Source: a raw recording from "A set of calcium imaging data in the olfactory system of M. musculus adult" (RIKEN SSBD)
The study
The authors use in vivo two-photon GCaMP imaging in adult mice at several levels of the olfactory system (sensory neuron cell bodies, their axon terminals in glomeruli, and mitral/tufted cells). The collection compares activity during nasal airflow and during odors at several dilutions.

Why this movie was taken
It is trial 4 at airflow rate 200 (probably mL/min) in field posterior1, one of repeated trials in a series that also includes rates 50, 100 and 300. It films mitral/tufted cell dendrites in glomeruli of the olfactory bulb; the GCaMP variant is not recorded. Left: fluorescence in gray. Right: the same field as dF/F against the mean of 0-9 s (black no change; red, yellow, white increasing; blue, cyan decreasing). Field 509 x 509 µm, 1.99 µm per pixel; 104 frames, 0.429 s apart, 0.0 to 44.2 s of a 45 s recording. Airflow times are not recorded; onset near 13 s is only inferred from other timing in the series, and the end is unknown. Frames are 3-frame running means, with blur and no motion or bleaching correction. Sniffs cannot be resolved; fast flicker or banding may be aliasing.

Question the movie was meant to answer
Does fluorescence in the mitral/tufted cell dendrites change during nasal airflow, and if so where, when and in which direction?

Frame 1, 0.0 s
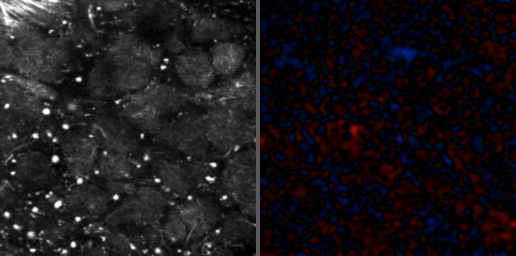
Mitral and tufted cells, the output neurons of the olfactory bulb, send their apical dendrites into glomeruli, where they branch into tufts. The dim rounded patches, roughly 60-100 µm across and packed side by side, are these tufts, and fine processes cross some of them. In the mouse, each glomerulus collects axons from sensory neurons expressing one receptor type. Those axons release glutamate onto the tufts, while periglomerular and short-axon cells shape the output through inhibition. Calcium entering active dendrites raises GCaMP fluorescence, so each patch reports the activity of one channel, pooled over its sister cells. The scattered bright puncta and the fibrous bundle at one corner are not clearly tufts; they may be autofluorescent material and surface connective tissue.

The experiment asks whether moving air alone drives these cells. Sensory neurons are known from other work to respond to air pressure as well as odor [PMC8007577], and inhibition could make some glomeruli fall while others rise.

The bulb is now at rest, before the inferred airflow onset. dF/F is mostly fine speckle around zero, with no glomerulus active as a whole. A patch only about 20 µm wide beside the central-left glomerulus sits about 16% above its baseline mean, and a small part of the upper-central glomerulus about 12% below. These are probably spontaneous or breathing-related fluctuations in a few dendrites.

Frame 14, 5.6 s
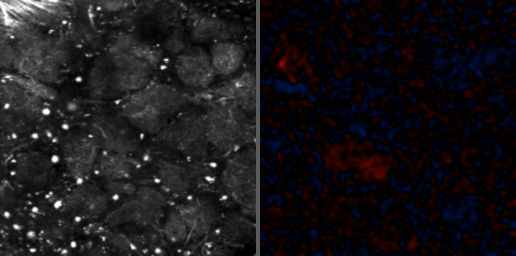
The bulb is still in its resting state, but individual glomeruli drift up and down on their own schedules. The small central-left patch that began high returned to baseline by about 2 s and dipped about 7% below it near 5 s. Two glomeruli just below it did the reverse: their tufts sat slightly under baseline at 1-2 s, and the left one dipped again near 4 s, yet both are now weakly above it, by about 4-8%. In the upper-left glomerulus, a thin bent process at the edge has just brightened, with only a patchy rise around it.

Changes confined to the outlines of single glomeruli suggest real calcium fluctuations, probably from spontaneous or breathing-linked sensory input shared by sister tufts and from local inhibition. The bent process is probably a dendrite of a single cell. The fall along the fibrous strip beside it fits less well; the tissue shows no measurable sideways shift here, so it is either a small focus change or a real fall in those fibres.

All these shifts are small and precede the inferred airflow onset. They set the background that an airflow response must exceed in size, duration or timing.

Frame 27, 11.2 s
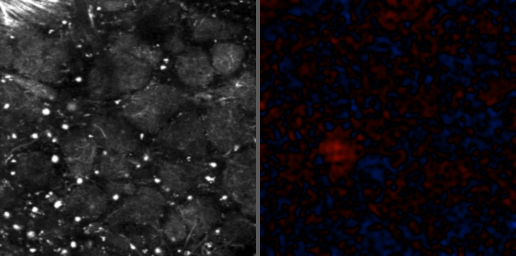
The bulb is still in its resting state, but one channel is now becoming active on its own. The left of the two neighbouring glomeruli returned to baseline by 6.4 s, flickered weakly up and down, then rose across most of its tuft from about 10.3 s and now stands about 10% above baseline. Its right neighbour, which rose with it at 5.6 s, now dips weakly below baseline. Their activity is therefore not locked together, as expected if each follows its own receptor input. Inhibition through periglomerular or short-axon cells could push the neighbour down, but a single weak pairing cannot show that.

The upper-left glomerulus lost its rise within a second, and the fibrous strip beside it flipped from below to above baseline by 7.3 s. The tissue did not shift measurably and nearby bright puncta kept their brightness, so the strip may carry its own spontaneous calcium signal.

The left tuft's rise precedes the inferred airflow onset, so it is probably spontaneous or breathing-linked. Because that onset is uncertain, whether the rise persists or spreads to other glomeruli will matter.

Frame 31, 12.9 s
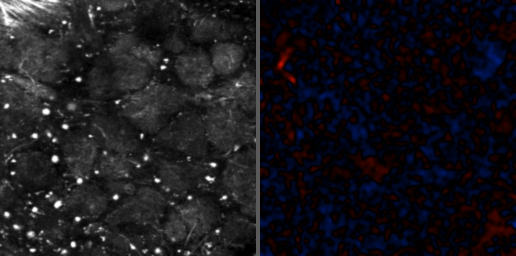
Activity is still moving between channels, and one fine process has lit up again by itself. The left tuft stayed raised until 12.0 s, then fell to baseline within one or two frames, so its event lasted about two seconds and did not spread. Its right neighbour is again weakly above baseline, and the glomerulus in the corner opposite the fibrous bundle has risen slightly since about 12.0 s. The two round glomeruli dipped in turn, one near 11.6-12.0 s and the other from 12.4 s.

At the edge of the upper-left glomerulus, the thin, bent process that flared near 5.6 s brightened again from 12.0 s and remains bright. This is probably calcium entering the dendrite of a single cell, perhaps during a burst of spikes, while the surrounding tuft stays near baseline. The adjacent fibrous strip dipped at the same time, so a small focus change could have contributed; the process outlasting most of that dip favours calcium.

With opposite signs and staggered timing, none of this yet looks like a common airflow response.

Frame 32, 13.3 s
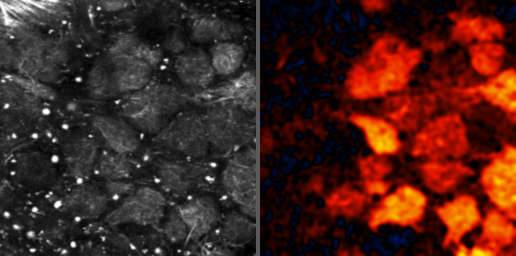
Many glomerular channels have now switched on together, the first common response in this trial. Within one frame interval, mitral/tufted tufts across the centre, the side away from the fibrous bundle and the lower field rise well above resting fluctuations, and several now stand out in raw fluorescence. The sharp glomerular outlines, with near-baseline gaps between them, argue for calcium entry rather than movement. Frame averaging blurs the exact onset and any order among glomeruli.

The timing fits the inferred airflow onset. Sensory neurons of many receptor types were probably driven at once, by mechanical force, trace odor in the air or a changed sniff, and released glutamate onto these tufts.

The response is selective. The right round glomerulus reverses its dip and rises, while its left partner barely changes. The left tuft that fired spontaneously stays near baseline, its right neighbour rises moderately, and the upper-left glomerulus stays quiet, its bright process fading. Receptor differences or local inhibition could explain this. Clear suppression is scarce, with only a weak dip below one strongly active glomerulus.

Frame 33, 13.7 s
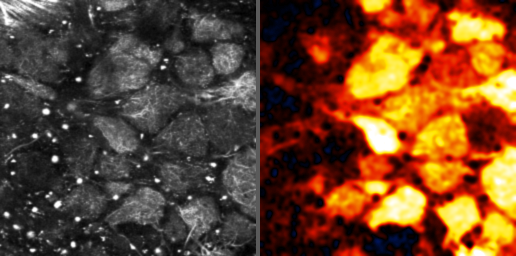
The airflow-timed response is still building: the mitral/tufted tufts that switched on at 13.3 s are now much brighter, with the tapered central glomerulus among the strongest. Sustained glutamate release from sensory axons, perhaps reinforced by excitation among sister tufts, probably keeps calcium rising, though frame averaging can stretch an abrupt onset into this ramp.

Recruitment also widens. The left round glomerulus, which barely changed before, now rises to about +30%, half the level of its right partner, so it is a weaker or later responder. A small patch beside the upper-left glomerulus and fine processes in the quiet left field also brighten, probably individual dendrites. The previously spontaneous left tuft still stays near baseline while its right neighbour climbs from about +24% to +40%, so even this adjacent pair receives very different drive. The faint haze between glomeruli may be out-of-focus dendrites.

Bright puncta beside active tufts show as dark holes in dF/F, supporting autofluorescent material. The weak dip below the strong lower glomerulus persists, consistent with local inhibition but not proof of it.

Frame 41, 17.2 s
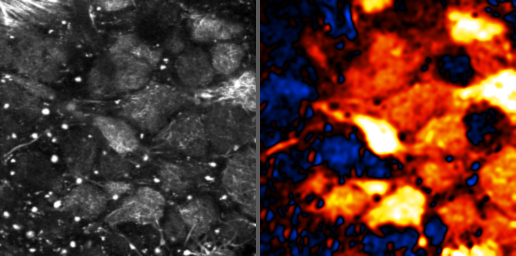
The bulb's common response peaks and then separates into sustained, adapting and suppressed channels. Most active tufts are brightest around 14.2-15.0 s. The glomerulus to the right of the strong lower one adapts fastest, losing about two thirds of its peak by 15.9 s. The large upper-central glomerulus and its neighbour below fade by about two thirds between 14.6 and 16.7 s. The tapered central and strong lower tufts also decline but keep nearly two thirds of their peaks, so their sensory axons probably keep releasing glutamate while others adapt or come under feedback inhibition. GCaMP decay alone would not readily explain such divergence.

Suppression is now clear. The previously spontaneous left tuft falls below baseline from about 14.6 s and reaches -19% by 16.7 s. Its right neighbour, the left round glomerulus and a dark glomerulus below the right round one lose brief rises and dip by 16.7 s. The upper-left glomerulus and the fibrous strip fall too. Lateral inhibition or loss of tonic input could do this; in other work, suppressed mitral/tufted calcium was nearly always matched by reduced glutamate input [PMC8059884].

A left-field process stays bright, and a thin process with a rounded end below the lower glomerulus brightens by 15.0 s: probably single neurites.

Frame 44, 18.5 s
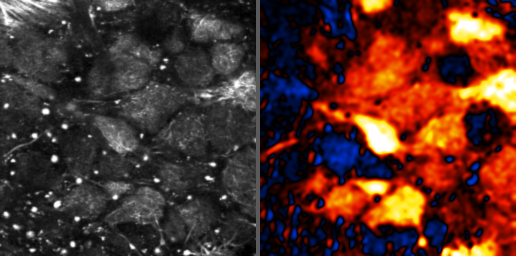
The response is now fading unevenly in the lower field, while other mitral/tufted tufts hold their calcium. The glomerulus to the right of the strong lower one, which had already lost most of its peak, falls from about +43% to +13%, with the steepest drop between 17.6 and 18.5 s. The large glomerulus at the right margin weakens from about +55% to +38% but stays active. The strong lower tuft and its left neighbour also decline gradually, so the strong tuft now looks like a late adapter rather than a fully sustained channel.

The tapered central glomerulus stays very bright, and the one to its right holds roughly steady. The lower part of the upper-central glomerulus even regains a little. A general end of airflow would not easily spare these. Falling sensory input or growing inhibition within particular glomeruli could explain it, but so could a breathing rhythm sampled too slowly, since different levels of the field are scanned at different moments.

The previously spontaneous left tuft and the left round glomerulus remain below baseline, so their suppression is lasting seconds, not a brief undershoot.

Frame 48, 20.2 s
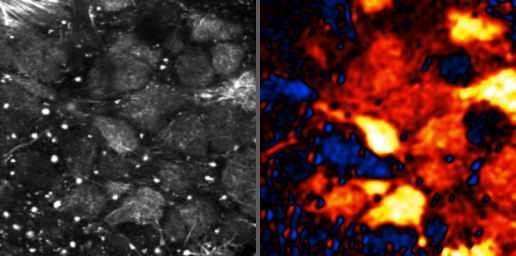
The mitral/tufted response is settling into a slow decline, with a gentle swing of one to two seconds running through many channels. The glomerulus to the right of the tapered one peaks near 18.9 s and then fades, the lower part of the upper-central glomerulus loses the little it had regained, and the tapered glomerulus dims slightly, though it remains among the most active. The large right-margin glomerulus brightens to 19.3 s, the weak one beside the strong lower tuft rises from about +13% to +25% by 19.7 s, and the strong lower tuft gains until 20.2 s, so calling it a late adapter was premature.

The swing peaks later in glomeruli farther down the field, in the order a slow scan visits them. It is therefore probably a breathing rhythm near 2 Hz, undersampled by the scan, with no true order among channels. Sensory adaptation and feedback inhibition could both produce the slower underlying loss.

Suppression persists but is shifting. The previously spontaneous left tuft stays below baseline while its right neighbour dips further, to about -14%, perhaps through growing local inhibition or loss of tonic input. The bright left-field process fades over the last second.

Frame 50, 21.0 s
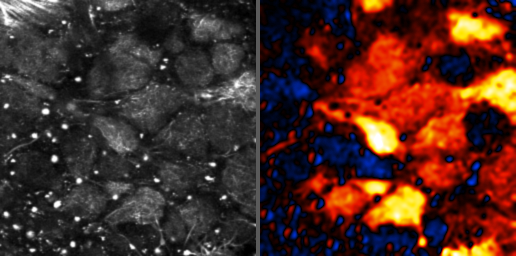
The airflow response continues at a reduced level, with only small shifts. In the lower field and at the right margin, calcium falls again: the strong lower glomerulus loses its modest gain though it remains among the most active, the right-margin glomerulus drops to about +24%, and the one beside the strong lower tuft sinks to about +10%, with small areas below baseline. Meanwhile the tapered glomerulus nearly holds, and the upper-central glomerulus and its neighbour below regain a little by 21.0 s.

These opposite changes argue against a shared end of airflow. They also need not mean that each glomerulus is separately regulated, because upper and lower glomeruli are scanned at different phases of a breathing rhythm that this frame rate cannot resolve.

Suppression is easing unevenly. The previously spontaneous left tuft moves back toward baseline, while its right neighbour, at almost the same level of the scan, stays clearly below. Inhibition of these two channels, or loss of their tonic input, may therefore be regulated separately, although the difference is small.

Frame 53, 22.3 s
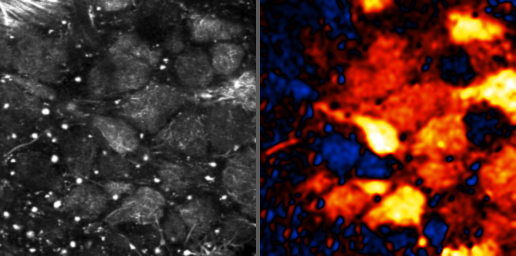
Many of the bulb's active channels regain some calcium, as the slow swing through the response turns upward again. Mitral/tufted tufts in the large right-margin glomerulus nearly double from 21.5 s, to about +47%, reversing their earlier fade. The glomerulus to the right of the tapered one and the tapered one itself strengthen a little, and the one beside the strong lower tuft edges up in patches. The strong lower tuft turns upward last, after 21.9 s, while the upper-central glomerulus is already fading.

Recovery within seconds means the earlier losses were not purely irreversible adaptation. A similar swing recurs in the other three trials at this rate, and its phase follows the scan, so undersampled breathing is the likeliest source.

The previously spontaneous left tuft falls clearly below baseline again and deepens across its outline by 22.3 s, so its easing was only temporary. Its right neighbour changes little, which supports separate control of the two, through local inhibition or changing tonic input. Such glomerulus-shaped changes favour calcium over tissue movement.

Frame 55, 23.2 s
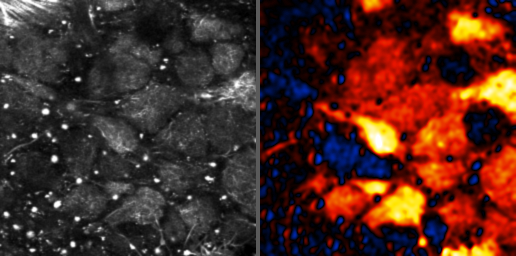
The bulb's upward swing reaches the lower field while channels scanned earlier already ease. The mitral/tufted tuft beside the strong lower glomerulus, which had fallen to about +10%, regains calcium across much of its outline, to about +30% at 22.7 s, and holds it at 23.2 s. A smaller gain near 19.7 s had come and gone, so this channel was never fully off. Its sensory axons were therefore not permanently desensitised, though it remains a modest responder.

The strong lower tuft and the right-margin glomerulus also peak at 22.7 s and then dim, while the tapered glomerulus and the one to its right have eased since 22.3 s. The lower glomeruli again lag those above, as expected if one breathing-linked rhythm is caught at different phases by the slow scan. This movement alone does not show separate control of each channel.

The suppressed left tuft and its right neighbour both stay about 13% below baseline, and their dips now nearly merge, so suppression persists about nine seconds after it began to appear.

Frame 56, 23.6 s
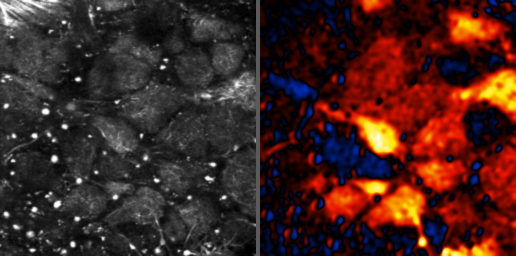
Calcium now falls in many mitral/tufted channels at once, a broader and more synchronous decline than the earlier swings. The strong lower tuft dims over most of its area, the glomerulus beside it loses much of its regained signal, and the right-margin glomerulus, the one right of the tapered tuft and the large central tuft above them lose roughly a third of their calcium. The tapered tuft falls less, by about an eighth, and the glomerulus between it and the strong lower one's right neighbour changes little. Reduced sensory drive is the simplest cause. The same drop begins at this time in the other three trials at this rate, so it is probably tied to the airflow rather than a chance pause in breathing.

The thin process leaving the strong lower tuft, with its rounded end of about cell-body size, instead brightens as the tuft fades. It may be one cell's dendrite and cell body, firing separately from its sisters. The brightening also recurs in the other trials, and nearby bright puncta stay constant, which favours calcium over a focus shift. The suppressed left pair stays below baseline.

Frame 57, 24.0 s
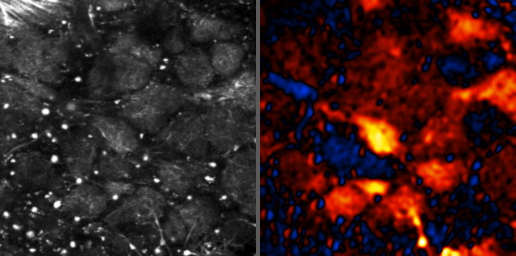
The shared fall in calcium that began at 23.6 s deepens and spreads, so the bulb's airflow response now appears to be collapsing in many channels. Mitral/tufted tufts in the strong lower glomerulus lose about two thirds of the calcium they held at 23.2 s, the weaker one beside it reaches baseline with parts below, and the right-margin glomerulus nears baseline. The large central glomerulus, the one right of the tapered tuft and the active ones farther up the right side also weaken. Sensory axons to many glomeruli probably reduce glutamate release together, and the end of airflow, about ten seconds after the inferred onset, is the likeliest reason.

The tapered tuft and the two glomeruli left of the strong lower one fade proportionally less, perhaps through lingering input or slower calcium clearance. The process leaving the strong lower tuft is brighter than at any time since 15.4 s, as if one cell is excited or released from inhibition when the drive stops. The quiet upper-left glomerulus also begins to rise. The left pair remains suppressed, without rebound.

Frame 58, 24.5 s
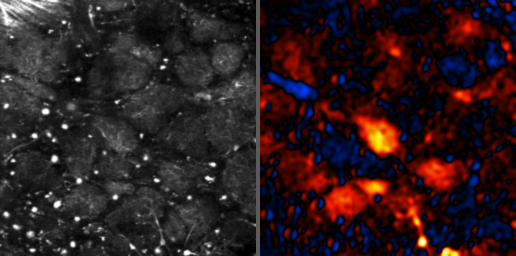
The shared calcium fall now reaches the right side in full, dividing the bulb's channels into those that switch off together and those that persist. The active mitral/tufted tufts farther up the right side lose most of their signal within one frame interval, leaving mainly a small focus. The large central glomerulus and the one right of the tapered tuft reach baseline or close to it, with patches below. The strong lower tuft also fades further. A shared loss of sensory drive, with GCaMP clearance shaping the decay, fits the end of airflow, though its timing is unrecorded.

The tapered tuft, the glomerulus below and right of it, and the two left of the strong lower tuft stay active, perhaps through lingering input or recurrent excitation. The upper-left glomerulus, weakly suppressed during the response, climbs to about +13%, so for it the loss of drive acts as a release.

Suppression diverges too: the left pair's dip eases slightly, as if inhibition is relaxing, while the right round glomerulus, a responder until now, dips below baseline across more of its outline. The left pair has rebounded before only briefly, so release is not yet established.

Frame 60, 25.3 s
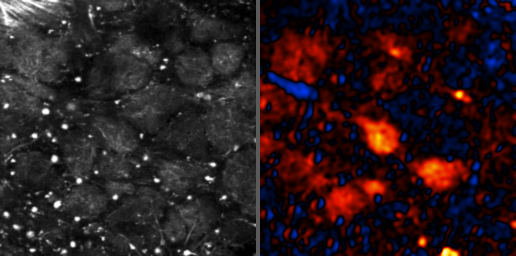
The bulb is moving from a broad airflow response to a different, sparser pattern. The strong lower glomerulus now reaches baseline, with patches below it. The process leaving it dims with its rounded end about a second after the tuft's main fall, so that cell's extra activity was brief. The large central glomerulus and the one right of the tapered tuft slip weakly below baseline, perhaps through lingering inhibition or lost tonic input.

Suppression lifts in the left pair, which is back near baseline by 24.9 s and slightly above it at 25.3 s. The left round glomerulus also eases, while its right partner stays about 10% below. This fits inhibition relaxing, or tonic input returning, as the drive stops, channel by channel.

The tapered tuft and the two left of the strong lower one fade slowly, while the glomerulus below and right of the tapered tuft gains calcium, which slow GCaMP clearance cannot explain. A small focus below the left round glomerulus also brightens steadily. Such rises at stimulus end resemble OFF responses known in neurons around glomeruli [PMC3578271]. The upper-left glomerulus holds its rise at about +16%; the same rise follows the collapse in the other trials at this rate, favouring calcium over movement.

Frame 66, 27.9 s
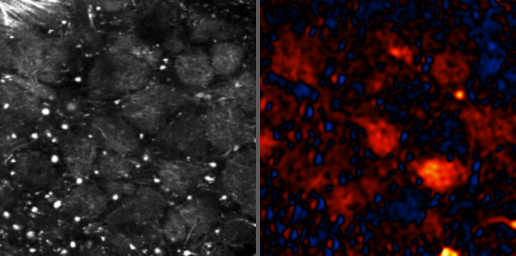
The bulb is now in a sparse after-response in which each channel follows its own course. The mitral/tufted tufts left of the strong lower glomerulus fade over one to two seconds, the smaller first, as expected if their lingering drive ends and calcium clears. The tapered tuft declines unevenly, pausing from about 26.6 to 27.5 s. The glomerulus below and right of it dims until about 26.6 s, then brightens again by 27.9 s, so renewed input or disinhibition probably sustains it.

The strong lower tuft dips about 6% below baseline from 26.2 s and stays there. Two channels that were suppressed during the response rebound instead: the left round glomerulus rises above baseline from 27.5 s, and the dark one below the right round glomerulus reaches about +12% by 27.9 s, perhaps as inhibition lifts or tonic input returns. The right round glomerulus, which had been excited, is lowest near 26.2 s, at about -15%.

The small focus below the left round glomerulus peaks at 26.2 s and then fades. A curved process at the lower right lights up at 27.5 s, probably a single neurite. The upper-left rise halves by 27.0 s and recovers slightly, while the strip's dip ends.

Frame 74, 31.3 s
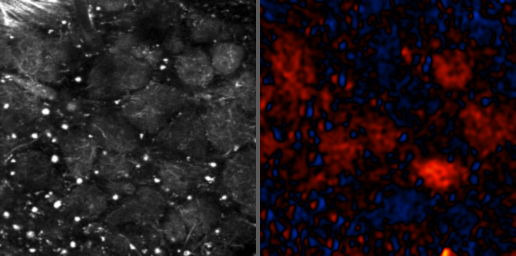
The after-response keeps thinning, but the left tuft, spontaneously active before airflow and suppressed during it, now switches on again. The tapered tuft loses much of its remaining calcium by 28.3 s, then lingers only slightly above baseline. Over the same half second the left tuft's mitral/tufted dendrites light up across its wedge-shaped outline, peak at about +25% near 29.2 s and settle to about half that by 31.3 s, without returning to baseline. Spontaneous or breathing-linked sensory input could drive this, now that the channel is excitable again; release from inhibition by the tapered tuft is possible, but a single exchange cannot show it. Its right neighbour rises only weakly.

The glomerulus below and right of the tapered tuft dims slowly yet remains strongest, so input probably continues there. The strong lower tuft stays weakly suppressed. The left round glomerulus and the dark one below its right partner hold small rises, longer than a brief rebound would predict, while the right round glomerulus returns near baseline.

The curved process goes dark by 29.2 s, consistent with a short event in one neurite. The upper-left glomerulus stays raised and its fibrous strip climbs from near baseline to about +15% without any measurable tissue shift, so both probably carry real calcium signals.

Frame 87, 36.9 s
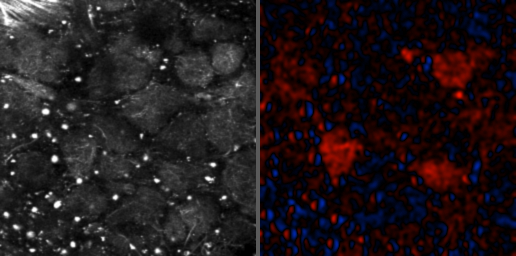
Individual channels are pulsing, as they did before airflow. The left tuft, still slightly raised from its pulse at 29.2 s, rises again from 33.0 s, peaks at about +28% near 33.9 s, sinks to about +7% by 35.2-36.0 s and is clearly active again by 36.9 s. Its mitral/tufted dendrites are probably driven by intermittent or breathing-linked sensory input. Its right neighbour dips below baseline at 35.2-36.0 s and then recovers, so the pair remains separately controlled.

The glomerulus below and right of the tapered tuft stays strong until 33.0 s, nearly drops out at 34.3 s, returns by 35.2-35.6 s and weakens again. Its drive is thus intermittent rather than steady. The two tufts move oppositely between 33.5 and 35.2 s, arguing against a field-wide focus shift, though not proving mutual inhibition.

The left round glomerulus stays modestly raised, and suppression of the strong lower tuft eases. The upper-left glomerulus and its strip peak together near 32.2 s and then decline. The small focus below the left round tuft, bright earlier at 26.2 s, lights up again from about 34.7 s, perhaps one neurite or cell.

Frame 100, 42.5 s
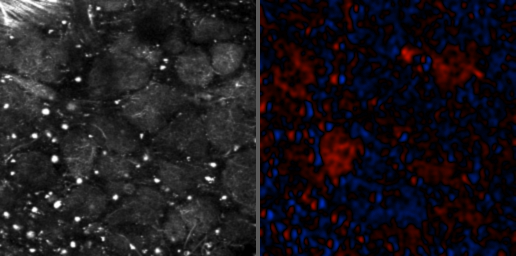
The bulb's surviving channels keep pulsing, but the two most active ones now briefly fall and recover together. Calcium in the previously spontaneous left tuft and in the glomerulus below and right of the tapered tuft drops nearly to baseline by 39.5 s, and both are active again by 40.8 s. They then part: the left tuft strengthens slightly by 42.5 s while the other fades. Their earlier opposite swings were therefore not a fixed seesaw of mutual inhibition. Separate, intermittent sensory inputs, sometimes aligned by breathing, are more likely. Bright puncta keep their brightness through the shared dip, which speaks against a focus shift.

The left round glomerulus weakens to 40.8 s without returning fully to baseline. A thin process lights up at its edge by 42.5 s, probably one neurite. The strong lower tuft again dips weakly, so its suppression had not ended. The upper-left glomerulus has a small rise at 37.8-38.6 s, shared by the fibrous strip, and then falls almost to baseline.

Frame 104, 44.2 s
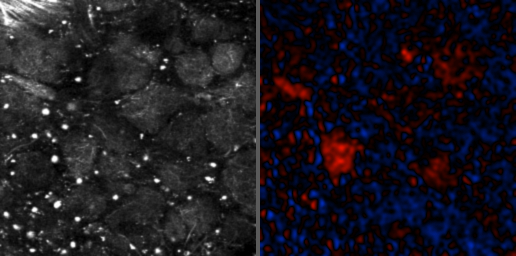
The bulb ends the trial in sparse, channel-by-channel pulsing, with its two most active glomeruli out of step again. Calcium in the previously spontaneous left tuft sags to 43.3 s, then climbs to about +19% by 44.2 s, its strongest level of this interval. The glomerulus below and right of the tapered tuft rises from 42.5 s, holds near +10% through 43.8 s and then fades slightly. Intermittent, separate sensory inputs remain the likeliest cause.

The left round glomerulus keeps only a weak rise, and the process at its edge fades by 43.8 s, a brief event consistent with one neurite. The strong lower tuft stays weakly suppressed, and its right neighbour slips from slightly above baseline to below it. In the upper left, the tuft is nearly back to baseline while the fibrous strip brightens without any tissue shift, so the strip appears to follow its own course.

Overall, many tufts rose near the inferred airflow onset, a few fell, and most of the response collapsed around 23.6-25 s, leaving patterned activity but no full return to rest.

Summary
Mitral/tufted cells sample sensory input through tufts in glomeruli, each normally receiving axons carrying one receptor type, while local interneurons adjust their output. Before about 13 s, only weak, separate calcium fluctuations appeared, including one spontaneous event in the left tuft at about 10.3-12.0 s. At 13.3 s, tufts in many glomeruli switched on together, most peaking at 14.2-15.0 s. Sensory drive was probably shared, but each channel processed it differently. The upper-central glomerulus faded early, the tapered one stayed bright, and the left pair and left round glomerulus fell below baseline from about 15-17 s. From 17 to 23 s, small swings with a period near 3 s ran through the active tufts; they follow the scan order and are probably undersampled breathing. Between 23.6 and 25 s, calcium collapsed in most active tufts, probably because drive dropped, while a few faded slowly and suppression of the left pair lifted. Afterwards activity was sparse. The left tuft rose again from 28.3 s and pulsed to the end, the glomerulus below and right of the tapered one stayed active and then pulsed, and the strong lower tuft stayed weakly suppressed.

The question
Partly answered. Fluorescence clearly changes, in both directions, at the time airflow is inferred to begin. Increases dominate: at 13.3-13.7 s they fill tufts across the centre, right side and lower field, many exceeding +150% at peak. Decreases are fewer, slower and weaker: about -15 to -19% in the left pair and around -5% in the left round glomerulus and a dark one below the right round glomerulus; the upper-left glomerulus and its strip also fall. The right round glomerulus falls to about -15% only after the response. Most increases end by 24-25.3 s. Movement is an unlikely general cause: the tissue shifts by only about 1 µm and bright puncta keep their brightness within about 2%. The onset and the collapse recur at nearly the same times in the other three trials at this rate, so both are probably tied to the stimulus. In one trial at rate 50 the onset is the same, but many tufts fade within a few seconds. Without recorded airflow times, breathing or a no-airflow trial, these data cannot separate mechanical force from trace odor or altered sniffing.

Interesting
1. The left tuft is spontaneously active, suppressed during the response, then active again. The suppression recurs in all four trials at this rate and is nearly absent in one trial at rate 50. This could mean lateral inhibition or lost tonic sensory input; in other work, suppressed mitral/tufted calcium was nearly always matched by reduced glutamate input [PMC8059884]. I am sure of the sequence and unsure of the cause. Imaging its sensory axon terminals together with its tufts, then blocking GABA receptors, would help separate these.

2. Channels that rise together diverge: the upper-central glomerulus loses about two thirds of its peak by 16.7 s, while the tapered one stays bright past 22 s. Receptor-specific adaptation or local inhibition could set each time course. I am confident in the divergence, less so in the mechanism. Varying airflow duration with odor-filtered air, while recording axon terminals and breathing at a faster frame rate, would test it.

3. A process leaving the strong lower tuft, with a rounded end of about cell-body size, brightens at 23.6-24.0 s as the tuft fades, and outlasts its main fall by about a second. A small focus below the left round glomerulus brightens from 24.9 s. Both recur in the other trials at this rate, so they look like responses to the end of the stimulus, as known for odor in neurons around glomeruli [PMC3578271]. I am fairly sure of the events, unsure of the cell types. Sparse labelling with volumetric imaging and varied airflow duration could test this.

